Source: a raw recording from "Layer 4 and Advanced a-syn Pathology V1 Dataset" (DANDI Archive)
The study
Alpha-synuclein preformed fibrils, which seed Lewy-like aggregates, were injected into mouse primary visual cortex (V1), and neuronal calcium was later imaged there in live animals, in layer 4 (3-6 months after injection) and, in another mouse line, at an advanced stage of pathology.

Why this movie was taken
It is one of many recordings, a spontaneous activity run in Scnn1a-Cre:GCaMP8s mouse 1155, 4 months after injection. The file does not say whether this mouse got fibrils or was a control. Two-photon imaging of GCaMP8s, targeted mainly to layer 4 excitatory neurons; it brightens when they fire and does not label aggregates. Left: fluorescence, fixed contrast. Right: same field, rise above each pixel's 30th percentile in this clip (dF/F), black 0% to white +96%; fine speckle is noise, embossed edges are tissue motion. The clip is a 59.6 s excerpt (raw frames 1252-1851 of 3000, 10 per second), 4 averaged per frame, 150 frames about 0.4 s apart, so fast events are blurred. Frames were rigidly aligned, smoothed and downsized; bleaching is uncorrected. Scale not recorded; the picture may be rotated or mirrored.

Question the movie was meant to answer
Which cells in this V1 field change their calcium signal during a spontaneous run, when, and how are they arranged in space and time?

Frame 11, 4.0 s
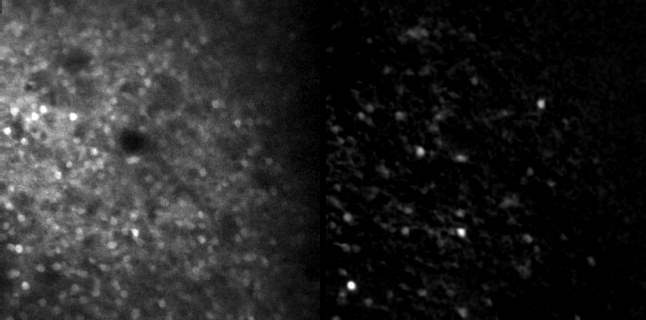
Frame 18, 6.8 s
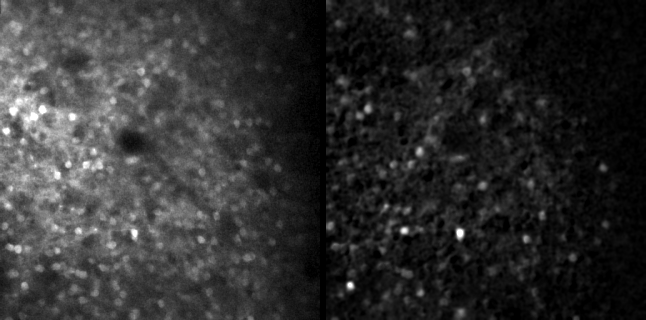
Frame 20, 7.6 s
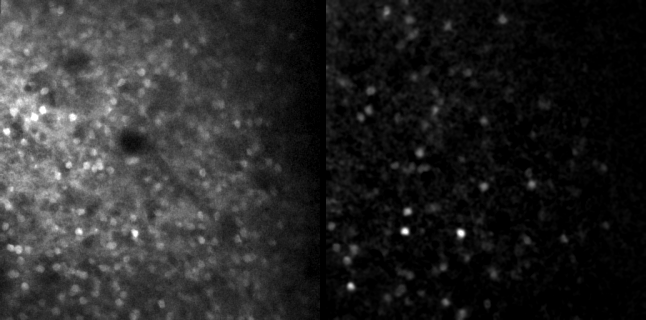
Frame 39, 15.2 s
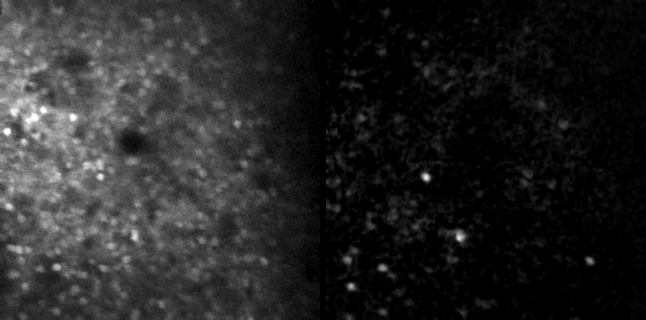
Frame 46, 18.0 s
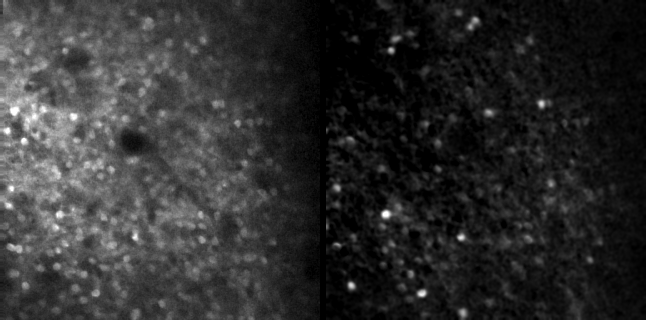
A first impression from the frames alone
Two separated loci appear active in the same three epochs and quiet in the same long gap. Seen: the touching pair below the vessel is raised at about 4-11, 15-20 and 46-57 s. Members of the dense-side patch are raised at about 6-11, 16-24 and 47-57 s. Both loci are mostly near baseline from about 28 to 45 s, when other neurons dominate the field. The individual cells taking part differ between epochs. Inference: the two loci could share a slowly varying input, so that co-activity is organised by subnetwork and not by distance. This would fit the absence of a general neighbour correlation in the summary. The match was chosen after viewing and rests on three epochs.

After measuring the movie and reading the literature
Two cell groups share a slow, widespread pattern
Two spots of nerve cells in a mouse's visual cortex brightened and went quiet together over one minute, but about a third of the active cells in view followed shared slow patterns too, and one clip cannot tell how much of that is nerve activity and how much is tissue movement.

Two touching neurons below a vessel, and six in a patch about 64 pixels away, seemed active in the same three epochs and quiet between.

What cannot be tested comes first. No frames outside this clip were available, the same mouse's other spontaneous run misses both loci, and behaviour, depth and treatment are unrecorded.

The co-activity itself is seen. The pair steps up at about 4, 15 and 46 s and is at baseline from 28 to 45 s; six of six patch cells are near baseline then too, while no single patch cell is strong in all three epochs. The patch mean follows the pair at r=0.81, above every time shift (maximum 0.48), without any one cell or epoch, and at p=0.010 when surrogates may choose their best patch. The match is slow and loosest in the first epoch.

The reader inferred a shared slow input organised by subnetwork. A shared pattern not ordered by distance is supported, but it is not particular to these loci. Two activity components from 150 cells more than 60 pixels from both explain 72% of the pair and 81% of the patch. Such distant components predict 65 of 210 active cells beyond every shift, about 7.5 expected: a sizeable minority, not the whole field. What remains between the loci (r=0.48) beats a fixed-patch surrogate, but not one allowed to choose its patch (p=0.38), and 129 of 210 cells find an equal partner.

Whether the pattern is firing or tissue movement is not settled. Background texture predicts the two components with R2 0.91 and 0.83, and once it is removed distant cells explain little of either locus (18% and 13%, near or below shift maxima). Texture also changes unusually at the pair's onsets, and epoch images resemble each other more than the gap. In favour of a neural share, lateral shift is under half a pixel, large-vessel contrast is nearly constant, quiet somata do not on average follow the pair, and 108 of 210 cells still follow distant cells after texture removal. Arousal, which moves tissue and drives neurons together, would fit both; that is inference.

All four other movies show the same long-range predictability (64 to 191 cells each), though excess cell-to-patch matches nearly vanish after texture and global removal.

The dataset record has no analysis. Groups of cortical neurons taking turns over seconds to tens of seconds are described in PMC11706777, leaving nothing clearly new. Nothing here bears on alpha-synuclein.

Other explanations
1. Focus change or tissue movement as main cause, about 20%. For: texture findings above; epoch images resemble each other (r 0.978-0.981) more than the gap (0.962-0.976), and texture component 1 correlates -0.59 with the pair; regressing texture from pixels over 60 px away cuts r to 0.43 (shifted 0.68-0.87); texture change near the steps at 3.6, 15.2, 46.0, 47.6 s is at percentile 100, 97, 99, 86, so tissue moved at onsets. Small vessels' ratios correlate 0.33 and -0.45 with the pair. Against: lateral residual at most 0.45 px; large-vessel contrast nearly constant, r 0.21; 40 quietest bright somata mean r 0.04, though SD 0.32 and means 0.025-0.047 in epochs, 0.019-0.034 in the gap; no evident vessel outlines in the difference map. Movement with real arousal-linked firing would look alike.
2. Private shared input to these two loci, about 10%. For: residual r 0.45-0.48 with fixed patch; patch neuropil r 0.73, 99.7th percentile of field. Against: not special after selection; residual member correlations run from -0.53 to 0.51; the soma at (134,213), 20 px from the pair, is active at 24-36 s instead.
3. Chance match of slow traces after selection, about 10% (p=0.010).
4. Fibril effect: not testable, treatment unknown.

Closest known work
Nearest: PMC11706777 (Rastermap; opened, passages). Same: in spontaneous activity, mouse cortical neuron groups take turns over seconds to tens of seconds, many patterns repeat, different subsets are active at different times; partly predicted by orofacial behaviour. Differs: tens of thousands of sensorimotor neurons with behaviour; not layer 4 of V1 in a fibril study. Left as new: nothing beyond this example.
PMC8376248 (ensembles; opened, passages): spontaneous ensembles in layer 2/3 visual cortex, circular-shift tests, spatial maps. Differs: layer and weeks-long tracking.
PMC11861588 (opened, passages): patches of layer 4 cells sharing eye preference, also in Scnn1a-Cre mice; a possible basis for separated loci. Differs: tuning, not spontaneous co-activity.
PMC8643497 (opened, passages): after striatal fibrils, pairwise correlation in somatosensory cortex rose during whisking, not when stationary. Differs: layer 2/3, nine months.
PMC7318612 (opened, passages): z-motion correction changed running correlations of synaptic signals in V1; relevant to rival 1, but for synapses.
PMC4974656 (not opened): weak spatial clustering of tuning in V1.

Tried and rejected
Neuropil spill: r 0.81-0.82 at 0, 0.7, 1.0 subtraction. Smooth drift: r 0.80 after quadratic time removal. Plain mean of other cells: follows neither locus (-0.33, -0.02), leaves r 0.85. One cell or epoch driving it: rejected. Vessel v3 ratio 0.835 at 28-36 s: discounted for adjacent active somata (inference). Processing: traces came from the left panel, not dF/F, so the 30th-percentile display cannot create them; four-frame averaging blurs onsets to 0.4 s; the left panel saturates in at most 1.9% of pixel-frames at any of these cells, which clips peaks; this is one plane, not a projection. The one-minute excerpt matters most: with three epochs, slow matches come easily. Residual axial movement is uncorrected.

